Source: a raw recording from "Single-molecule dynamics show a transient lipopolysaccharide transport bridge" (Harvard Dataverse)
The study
The authors label one subunit at a time of the LPS transport machine (LptA, B, C, D or E), which carries LPS from the inner to the outer membrane, and film single molecules in bacteria (inferred to be live Escherichia coli). Fast recordings serve for tracking, slower ones for spot lifetimes.

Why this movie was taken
It is one of many lifetime recordings, here of untreated cells. Grey is labelled LptC, the inner-membrane-anchored subunit (tag and dye unknown). TIRF lights only the cell side next to the coverslip; cell outlines are not shown. It has 150 frames, 0.50 s apart, 0 to 74.8 s, the start of a 200 s recording; no stimulus is recorded. The view is a spot-rich 30.7 µm square crop, 0.080 µm per pixel, smoothed and background-subtracted, at one fixed contrast (brightest objects saturate), without bleach or drift correction. Spots are diffraction-limited and can also vanish by bleaching, blinking or leaving the lit zone; some may be dye on the glass.

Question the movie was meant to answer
How long do individual LptC spots stay visible at one place, and how do they behave meanwhile?

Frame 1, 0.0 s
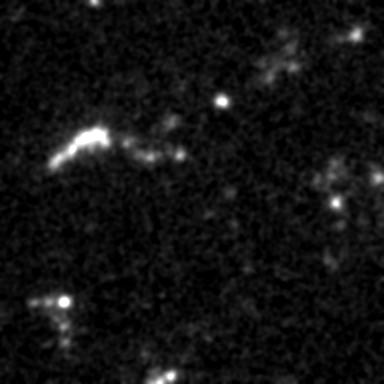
These bacteria, inferred to be live E. coli, must keep moving LPS from the inner membrane, where it is finished, to the outer leaflet of the outer membrane. From other work, the ABC transporter LptB2FG extracts LPS and passes it to LptC, whose single helix anchors it in the inner membrane. LptC's periplasmic domain then hands LPS to LptA, which connects to LptD/E in the outer membrane. An LptC held in such a bridge should stay nearly still, whereas one free in the inner membrane should diffuse and blur. Spot lifetime may therefore report bridge stability, with bleaching setting an upper limit.

At the start, LptC is spread very unevenly between untreated cells. One curved, saturated band about 5 µm long is probably a heavily labelled cell or a joined pair, though a damaged cell that took up dye would look similar. Beside it, LptC forms a fainter chain of spots, probably along a neighbouring cell. Elsewhere, cell-sized hazy patches contain a few brighter foci, as expected for a mixture of mobile and confined molecules. The bright, isolated spot with no haze around it could be LptC in a sparsely labelled cell or dye on glass. A single frame cannot show which spots are immobile.

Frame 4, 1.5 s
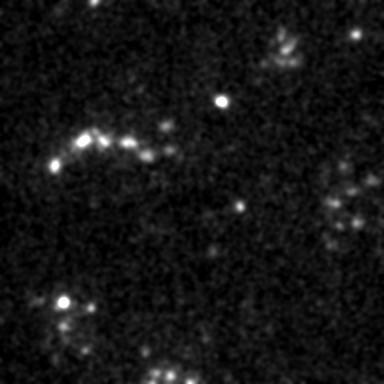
LptC now separates into two kinds of behaviour. A few molecules or clusters hold their place, including the isolated bright spot and the brightest focus in the lower-left group, which stay put in every frame over 1.5 s. Such stillness fits LptC held in a bridge, but dye stuck to glass would look the same, especially for the isolated spot. Most other LptC foci reshuffle or change brightness between half-second frames. In the right-hand cell group, the brightest focus is lost after 0.5 s and weaker ones appear in new places, probably through diffusion in the inner membrane plus blinking, though identities cannot be linked.

The heavily labelled band loses about a third of its signal and thins into separate foci, mostly between 1.0 and 1.5 s. The neighbouring chain does not gain enough to account for the loss. Bleaching, blinking or diffusion of LptC round the cell and out of the lit zone could each contribute, and 1.5 s cannot separate them. A lone spot also appears at 1.5 s near the centre, from entry, unblinking or dye landing.

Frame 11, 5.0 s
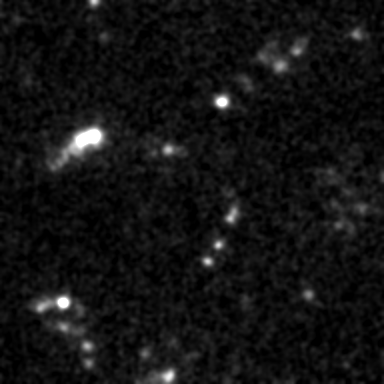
LptC continues to show a few long-held positions amid a rapidly changing population. The isolated bright molecule or cluster and the brightest lower-left focus have now stayed put for 5 s, while foci around the latter keep rearranging. That contrast is consistent with confined and mobile LptC coexisting in one cell, though dye on the glass remains possible.

The heavily labelled band dims to less than half of its starting signal by 3.0 s, then recovers to saturation in its upper part by 4.5–5.0 s. A recovery this quick rules out bleaching as the main cause of the dip: blinking, LptC diffusion through the lit zone, or slight cell movement must contribute. The neighbouring chain meanwhile falls to about a third of its starting signal. The two changes cannot be linked, because no focus can be followed from one to the other.

Near the centre, scattered foci give way by 5.0 s to a row spanning about 4 µm, suggesting a sparsely labelled cell. The earlier lone spot there was therefore probably cellular LptC rather than dye on glass.

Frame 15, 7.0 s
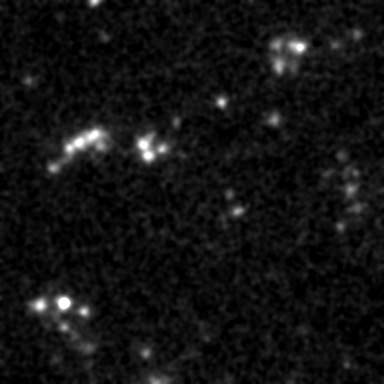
Individual LptC lifetimes now begin to show, with some molecules ending a stationary stay and others beginning one. In the sparse central cell, one focus holds its place through 6.0 s and is gone by 6.5 s, while the foci at the other end shift but persist. An abrupt loss without a track leading away fits bleaching, blinking or release into fast diffusion equally well.

The isolated bright spot stays saturated until 6.5 s, then loses roughly 40% of its signal at 7.0 s without moving. Partial loss in one place could mean several dyes, some bleached or dark. A dye going dark part-way through one exposure would look the same, so a single dimmer frame does not count the dyes. In the lower-left group the brightest focus persists, and a neighbour appears at 6.0 s and stays, as confined LptC would.

The heavily labelled band dims into a chain of foci, while the group beside it brightens strongly at 7.0 s. LptC cannot cross between the inner membranes of separate cells, so if these are two cells each probably fluctuates independently through blinking and diffusion.

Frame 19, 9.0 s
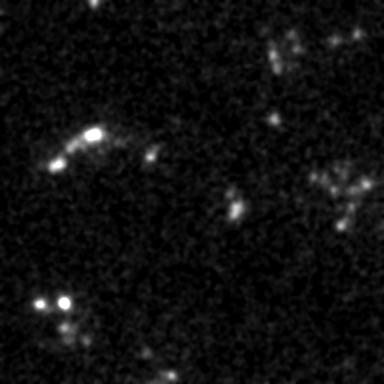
LptC's confined population shows more clearly now, because single molecules or small clusters hold still inside cells whose other LptC keeps rearranging. In the right-hand group, most foci dissolve into haze at 8.0 s and re-form elsewhere by 9.0 s, yet one weak focus at the group's lower end stays put throughout. That fits an LptC held in a bridge among freely diffusing ones. In the lower-left group, the brightest focus and its outer neighbour persist, while the inner neighbour holds until 8.5 s and is nearly gone at 9.0 s.

The isolated bright spot, already dimmer at 7.0 s, is gone at 7.5 s. Its stay of at least 7 s ends at one site with no track leading away, so bleaching, blinking or release would all fit. A weaker lone spot nearby stays. Neither sits in haze, so either could be dye on glass.

The sparse central cell loses its brighter focus by 8.0 s and shows light at almost the same site again at 9.0 s, brighter and broader. Blinking or a new LptC arriving could do this, so a disappearance need not mean a bridge came apart. The group beside the heavily labelled band falls back to essentially one focus, so its 7.0 s brightening was transient.

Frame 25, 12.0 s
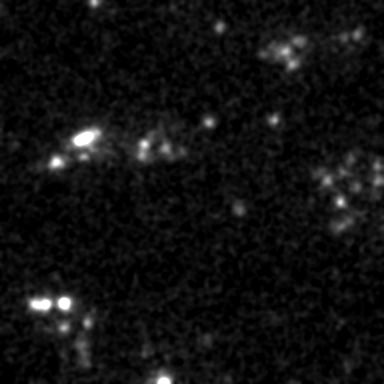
LptC keeps showing both confined and mobile behaviour, and one confined molecule or cluster may now be letting go. In the right-hand group, the focus at the lower end keeps its site, where weak light has been visible for almost the whole 12 s, but it weakens and broadens between 11.0 and 12.0 s. Another focus appears nearby at 11.5 s and stays. Release into inner-membrane diffusion could do this, though bleaching plus newly arriving LptC fits too. The central cell's pair dims between 11.0 and 11.5 s to one faint spot, leaving bleaching, blinking and release equally open.

In the lower-left group the brightest focus persists at 12 s. Its inner neighbour, almost dark at 9.0 s, returns at the same site at 9.5 s and is lost by 10.5 s, as a blinking dye or a recaptured LptC would behave. Its outer neighbour becomes a double from 10.5 s, probably as another LptC joins or unblinks alongside.

The group beside the heavily labelled band brightens again, and at 10.0 s foci bridge the gap between them, clearing by 11.5 s. They may be one long cell or touching cells, although no LptC can be tracked across. A new lone spot appears beyond this group at 12.0 s.

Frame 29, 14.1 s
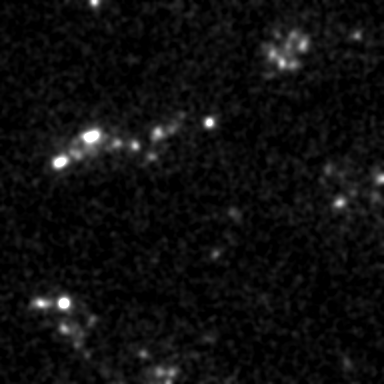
LptC's confined stays stand out against fast rearrangement. In the right-hand group, the focus that appeared at 11.5 s still holds its place at 14.1 s, even at 13.6 s when most foci around it have faded. That fits an LptC held in a bridge while its neighbours diffuse. In the lower-left group, the brightest focus persists, while its outer double shrinks to one weaker spot by 14.1 s, probably as a dye bleaches or blinks or an LptC leaves.

The foci beside the heavily labelled band spread from 13.1 s into a nearly continuous chain reaching the band. This longer-lasting bridge strengthens the case for touching or end-to-end cells; a chain of about 10 µm seems long for one normal *E. coli*.

The central cell again shows faint foci in a row, as expected from sparse labelling. Of the isolated spots nearby, one stays and brightens, while two vanish without visible movement, by 13.1 s and 14.1 s, so bleaching or blinking cannot be separated from release.

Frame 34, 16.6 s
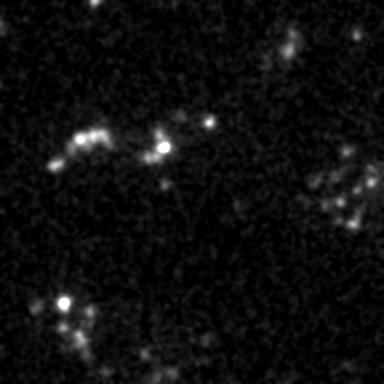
LptC begins one confined stay and ends others over these 2.5 s. In the group beside the heavily labelled band, a weak focus at 15.6 s brightens to saturation by 16.1 s and is still there at 16.6 s. Such a fast rise in one place fits mobile LptC being captured, but also dyes unblinking or entering the lit zone; the strong brightness suggests more than one dye. The foci spanning the gap to the band clear by 16.1 s, so that bridge was again transient and says little about whether the cells are joined.

At the band's far end, LptC's saturated focus weakens from 15.6 s and elongates by 16.1 s, as release or bleaching amid mobile molecules would produce. In the lower-left group, the brightest focus persists, while its outer neighbour fades into haze between 15.1 and 15.6 s. In the right-hand group, the focus seen since 11.5 s dims at 15.1 s yet keeps its place, now about 5 s, while foci around it re-form.

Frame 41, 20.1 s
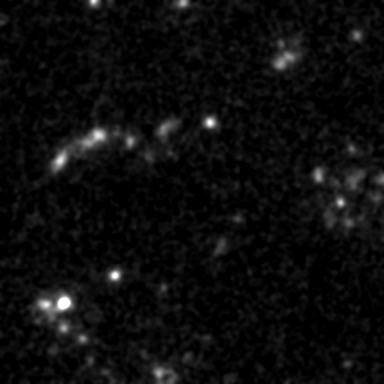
One LptC stay now seems to run from start to finish. In the group beside the heavily labelled band, the focus that brightened by 16.1 s holds its place for about 3 s. It weakens from 18.1 to 18.6 s, recovers at 19.1 s, is replaced by fainter light slightly to one side at 19.6 s, and is gone by 20.1 s. The reversible dip points to blinking or to a second LptC at the site, and the final sideways shift would also fit release into diffusion. A weaker focus below it stays fixed until 19.1 s and then disappears.

In the right-hand group, the focus seen since 11.5 s remains in place while its neighbours rearrange, extending that stay to more than 8 s. A second fixed focus begins at about 17 s at the group's outer edge and is still there at 20.1 s, as another newly confined or unblinking LptC would be. The brightest lower-left focus and a weaker one beneath it also persist.

Between that group and the band, an isolated spot appears at 18.6 s and stays. With no surrounding haze or visible approach, dye landing on glass is as plausible as LptC in a sparsely labelled cell.

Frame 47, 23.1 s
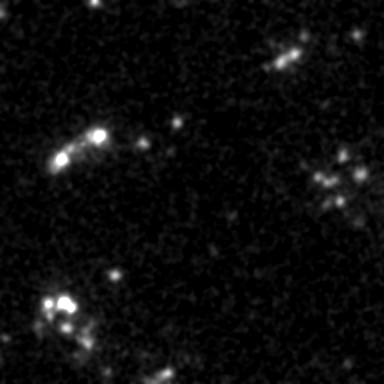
LptC's clearest event here is an abrupt end to a stay. A compact lone spot beyond the group beside the heavily labelled band, present since 12.0 s, stays bright through 21.1 s and is gone at 21.6 s, after about 9 s. Such a one-step loss is what a bleaching or blinking dye would give. Release into fast diffusion remains possible, and so does dye on glass, since the spot lies off the rows that LptC traces in that group.

In the lower-left group, the brightest focus gains a close neighbour at 21.6 s that stays to 23.1 s, as a newly confined or unblinking LptC would. The weaker focus beneath also persists. Two foci in the right-hand group keep their positions while those between them re-form: the inner one, seen since 11.5 s, has now stayed more than 11 s, and the outer one about 6 s.

LptC in the central cell instead looks mobile: a close pair at 20.6 s becomes one focus, then two separated ones, then fades. The band's upper focus spreads into a chain at 22.6 s and is compact and saturated by 23.1 s, too reversible for bleaching alone. The newer isolated spot stays fixed but dims at 23.1 s.

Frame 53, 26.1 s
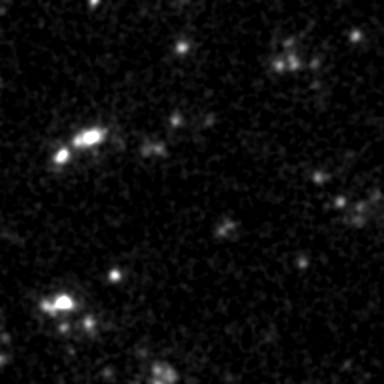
LptC makes a brief stop in the central cell: a focus appears there by 24.1 s, brightens sharply at 24.6 s, and dims into a close double at 25.1 s. By 25.6 s only weak light remains, shifted 1–2 µm along the cell. That order fits a short capture followed by diffusion in the inner membrane, although separate molecules blinking could look similar.

In the right-hand group, LptC shows the opposite. Two foci keep their places through 26.1 s while the others around them flicker and fade. If one is that seen since 11.5 s, its stay now exceeds 14 s, as a long-lived bridge would allow.

In the lower-left group, the brightest focus loses the close neighbour gained at 21.6 s by 23.6 s, and another appears on its opposite side by 25.6 s. The newer isolated spot regains its brightness without moving, so its dimming at 23.1 s was not permanent bleaching. Another lone spot, above the group beside the band, is clear by 24.1 s and stays; dye on glass remains possible.

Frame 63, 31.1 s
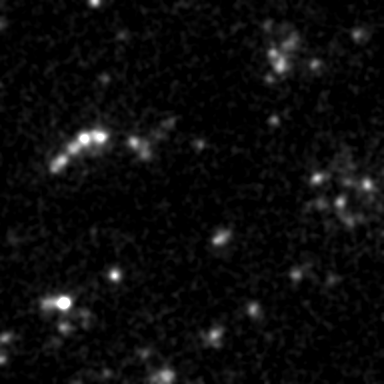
LptC shows three fates over these 5 s: one stay ends, several continue and a new one begins. The lone spot above the group beside the band stays fixed and bright through 29.1 s and is gone at 29.6 s, after about 5 s. Loss without fading or a departing track is what one bleaching dye would produce, so its lifetime need not measure bridge breakdown.

In the right-hand group, the inner of the two long-held foci does not move while its neighbours re-form, and its stay approaches 20 s. The outer one also keeps its site. A second focus lies against it at 28.1–29.1 s and is gone at 29.6 s, when the outer focus is brightest, so a mobile LptC probably paused there briefly or joined it.

In the central cell, LptC foci appear about 3 µm apart at 28.6 s; one is lost by 29.6 s, while the other holds to 31.1 s, probably newly confined. The heavily labelled band's two clusters spread along its whole length from 27.1 s and keep rearranging, as a largely mobile LptC pool would. The brightest lower-left focus persists.

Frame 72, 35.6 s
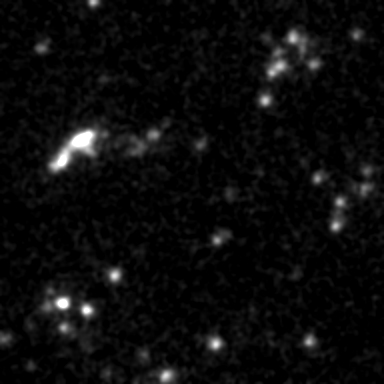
LptC in the heavily labelled band grows brighter over these 4.5 s. Its chain of foci merges into a saturated patch by 32.6 s, and its far end saturates too by 35.6 s. Bleaching cannot do this; mobile LptC diffusing round the inner membrane into the lit zone or dyes unblinking could, as could cell movement. A short spur, fixed beside the patch from 34.1 s, may be LptC confined across the cell's width or in a touching cell. The neighbouring group nearly vanishes at 35.1 s, then partly returns.

In the right-hand group, both long-held foci keep their places, the inner for about 24 s and the outer for about 18 s. A third focus, on the group's far side, saturates at 32.1–32.6 s and drops to weaker light at the same site by 34.1 s, as bleaching, blinking or partial release would allow. A new fixed focus begins at the group's lower end at about 35 s.

In the lower-left group, the brightest focus persists, and a new neighbour, weak at 35.1 s, brightens in place by 35.6 s, as LptC capture or unblinking would produce. Several lone spots without haze also appear or brighten between 31.6 and 35.6 s; these could be dye on the glass as easily as LptC in sparsely labelled cells.

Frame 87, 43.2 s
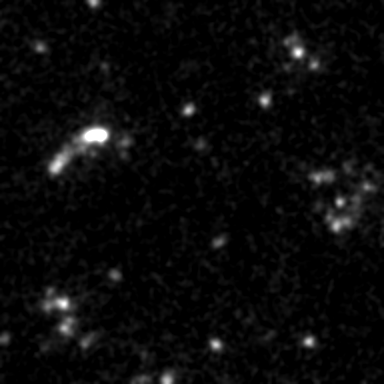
LptC gives two clear steps here. The newer isolated spot stays bright to 39.2 s, is nearly dark at 39.7 s, then holds at about 40% of its former level to 43.2 s without moving. The brightest lower-left focus, saturated since the start, loses about a third of its light between 42.2 and 43.2 s and also stays put. Partial loss at one site suggests several dyes, with one or more bleaching or in a long dark state, rather than a whole complex leaving a bridge. The still lower-left focus is therefore probably a cluster.

In the lower-left group, LptC at the neighbour that brightened at 35.6 s stays bright to 37.1 s, fades by 38.2 s and is lost by 39.2 s, so this was only a short stop or brief unblinking. Beside the band, another LptC focus switches on at 36.1 s, holds its site to 40.2 s, then weakens and spreads.

In the right-hand group, the inner focus keeps its place throughout, reaching about 32 s, and the outer reaches about 26 s.

The band's saturated patch breaks into weaker foci by 40.7 s, and LptC saturates again by 43.2 s about 1 µm nearer its neighbour, as a mobile pool could. A new lone spot appears by 42.7 s.

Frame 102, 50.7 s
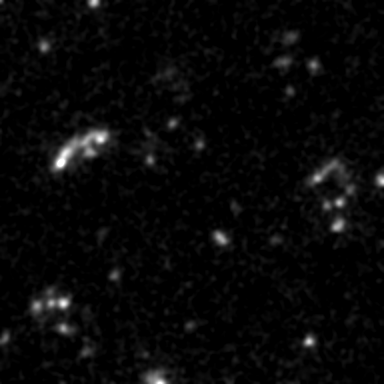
LptC again splits into fixed and mobile molecules. Beyond the group beside the heavily labelled band, one weak lone focus holds its place throughout these 7.5 s, while a brighter one near it appears at 47.7 s and fades away by 49.2 s. The right-hand group's inner focus also stays, reaching about 39 s, and its outer and lower-end foci hold as well.

In the cell group above it, one outer focus remains fixed while its neighbours rearrange. The lone spot below them keeps nearly full brightness through 48.7 s and is gone at 49.2 s, a stay of about 13 s. A one-step loss of this kind is typical of a single dye bleaching, though blinking or release could also end it.

In the central cell, LptC fades by 44.2 s, but a focus returns near the same site by 49.2 s and brightens by 50.7 s. Recapture or unblinking would explain this.

The band's upper cluster dims, recovers by 49.2 s, then spreads along the cell, probably as mobile LptC redistributes. The brightest lower-left focus persists, now with two neighbours.

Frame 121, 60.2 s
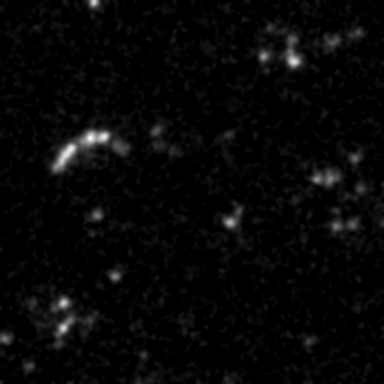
LptC ends two long confined stays here. In the right-hand group, the inner focus, still and steady in brightness since 11.5 s, is present at 53.2 s and gone at 53.7 s. No track leads away and no weak light remains at the site, so this stay of about 42 s ends in one step, as a single bleaching dye would; a sudden release or blink cannot be excluded. In the group above, the outer focus that had been fixed before 50.7 s holds until 54.2 s and is gone by 55.2 s, with the same three readings. The right-hand group's outer and lower-end foci keep their places to 60.2 s, about 43 and 25 s so far.

The lone spot below that group drops to about 40% between 55.7 and 56.2 s and holds there. This suggests several dyes, some bleaching or going dark.

In the central cell, LptC fades by 53.7 s. A focus about 1.5 µm away flickers on at 55.7 s, off at 56.2 s and on again from 56.7 s, then saturates and stays, as blinking or capture would allow.

The band's upper cluster is compact from 52.2 to 55.2 s, then spreads, while the group beside it almost vanishes at 58.7 s before partly returning, as a mobile, blinking pool would. The brightest lower-left focus and the one beneath persist; both neighbours are lost by 57.2 s.

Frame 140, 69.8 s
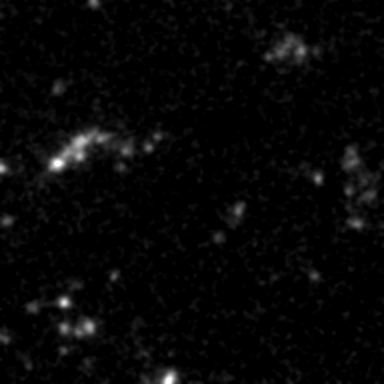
In the right-hand group, one LptC stay ends and another continues. The lower-end focus, fixed for about 25 s, is lost just after 60.2 s. The outer focus keeps its place at 66.8 s, when nearly every other focus there has faded, and those others re-form by 69.8 s. This fits one confined LptC, or small cluster, among mobile ones; its stay, begun at about 17 s, now passes 52 s.

In the central cell, LptC at the focus that appeared by 57.2 s holds to 63.8 s, then drops to faint light that remains at the site. Brighter light lies about 1 µm along the cell by 65.3 s and is weak by 68.3 s. Release of one LptC into diffusion would produce this, though one dye bleaching while a second molecule unblinks could mimic it.

The lone spot below the right-hand group, weak since 56.2 s, disappears between 66.3 and 66.8 s; this second step supports several dyes going dark. Another weak lone spot appears at 66.3 s about 5 µm away, too far to be the same one.

LptC in the group above the right-hand one stops briefly at 66.8–68.8 s, then only haze and weaker foci remain. The band keeps rearranging, and the brightest lower-left focus and the one beneath persist.

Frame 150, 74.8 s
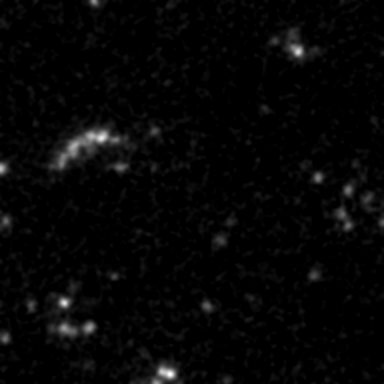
LptC shows why a vanished spot need not mean a broken bridge. In the lower-left group, a focus beside the lower of the two long-held ones weakens from 71.3 s, is lost by 73.3 s, and light returns within about 0.4 µm at 74.8 s. Blinking or recapture would explain this, and so would another mobile LptC passing the same place. A weak lone spot below the right-hand group stays fixed throughout; with no haze around it, it may be dye on glass.

In the heavily labelled band, LptC's upper cluster saturates at 71.3–72.3 s, dims at 72.8 s, partly recovers and spreads along the cell by 74.8 s, as mobile molecules would after a brief gathering. In the group above the right-hand one, LptC sinks to haze, then a fixed focus brightens from 73.3 s, through capture or unblinking.

The right-hand group's outer focus never moves, so some LptC probably stays confined there for about 58 s, from 17 s to the end, with its own end still unseen. A second fixed focus, begun at about 70 s in the middle of the group, also remains at 74.8 s.

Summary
From other work, LptB2FG extracts LPS from the inner membrane of *E. coli* and passes it through LptC, then LptA, to LptD/E in the outer membrane. LptC in an assembled bridge should be nearly still, whereas free LptC should diffuse; in another system, linking the inner-membrane protein TolA to the outer membrane does slow its diffusion (PMC5852019). This movie fits such a mixture but does not show bridges directly. From 0 to 74.8 s, two lower-left foci keep their sites, while foci around them come and go within seconds. The brighter one loses light at about 42 s, so it is probably a cluster; the weaker one stays about equally bright. In the right-hand group, the inner focus stays from 11.5 to 53.2 s (about 42 s) and vanishes in one step, the outer from about 17 s to the end (at least 58 s), and the lower-end one from about 35 to 60.2 s. Elsewhere, stays are shorter: about 3 s beside the band (16.1–19.6 s), 5 s at a lone spot (24.1–29.1 s) and 7 s in the central cell (56.7–63.8 s). The heavily labelled band dims and recovers repeatedly, so bleaching alone cannot explain its swings. Over the movie, however, total LptC signal falls to roughly a third: to about 60% in the band and about 15% in the group beside it. The steady weaker lower-left focus argues against lost focus, so bleaching probably depletes the labelled pool. No stimulus is recorded.

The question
Partly. LptC spots stay at one place from about 1 s (central cell, 24.1–25.1 s) to at least 75 s (lower-left foci). Some end abruptly (right-hand inner focus, 53.2–53.7 s), some dim in steps (lone spots, 39.2–39.7 and 55.7–56.2 s), and many shift or merge into haze. The longest stays are lower limits, and successive molecules could share a site. One-step losses at constant brightness are what a single dye bleaching would give, and sites that go dark and light again show that disappearance is not necessarily release. In another LptC recording with dark gaps between exposures, stays lasted about as many frames although the frames were 2.5 times further apart. That fits light exposure limiting visible lifetime, but with a different day and unmatched exposures it is only suggestive. Bridge lifetime therefore cannot be read directly; that needs many tracks, the full recording and matched bleaching controls.

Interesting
First, the three longest right-hand stays (inner, outer and lower-end foci, all present at 43.2 s) lie at or near the ends of short rows traced by LptC over the movie, which are probably separate cells. LptC might be held more often near cell ends, or the fluctuating rows may mark the outlines poorly. I am sure of the stays, only moderately of the outlines. Cell outlines and LptD in a second colour would test this.

Second, the band's brightest point lies in its upper half in about three quarters of frames (9.0, 23.1 and 43.2 s, for example). LptC might gather there, or that membrane might lie closer to the glass. The recurrence is clear; enrichment is uncertain. A uniform membrane marker and outlines would help.

Third, LptC signal differs greatly between cell groups throughout, and the band stays brightest and fades least. This could reflect expression, dye entry or a damaged envelope; the difference is clear, the cause unknown. A viability dye, cell outlines and LptC quantification by an independent tag would separate these.

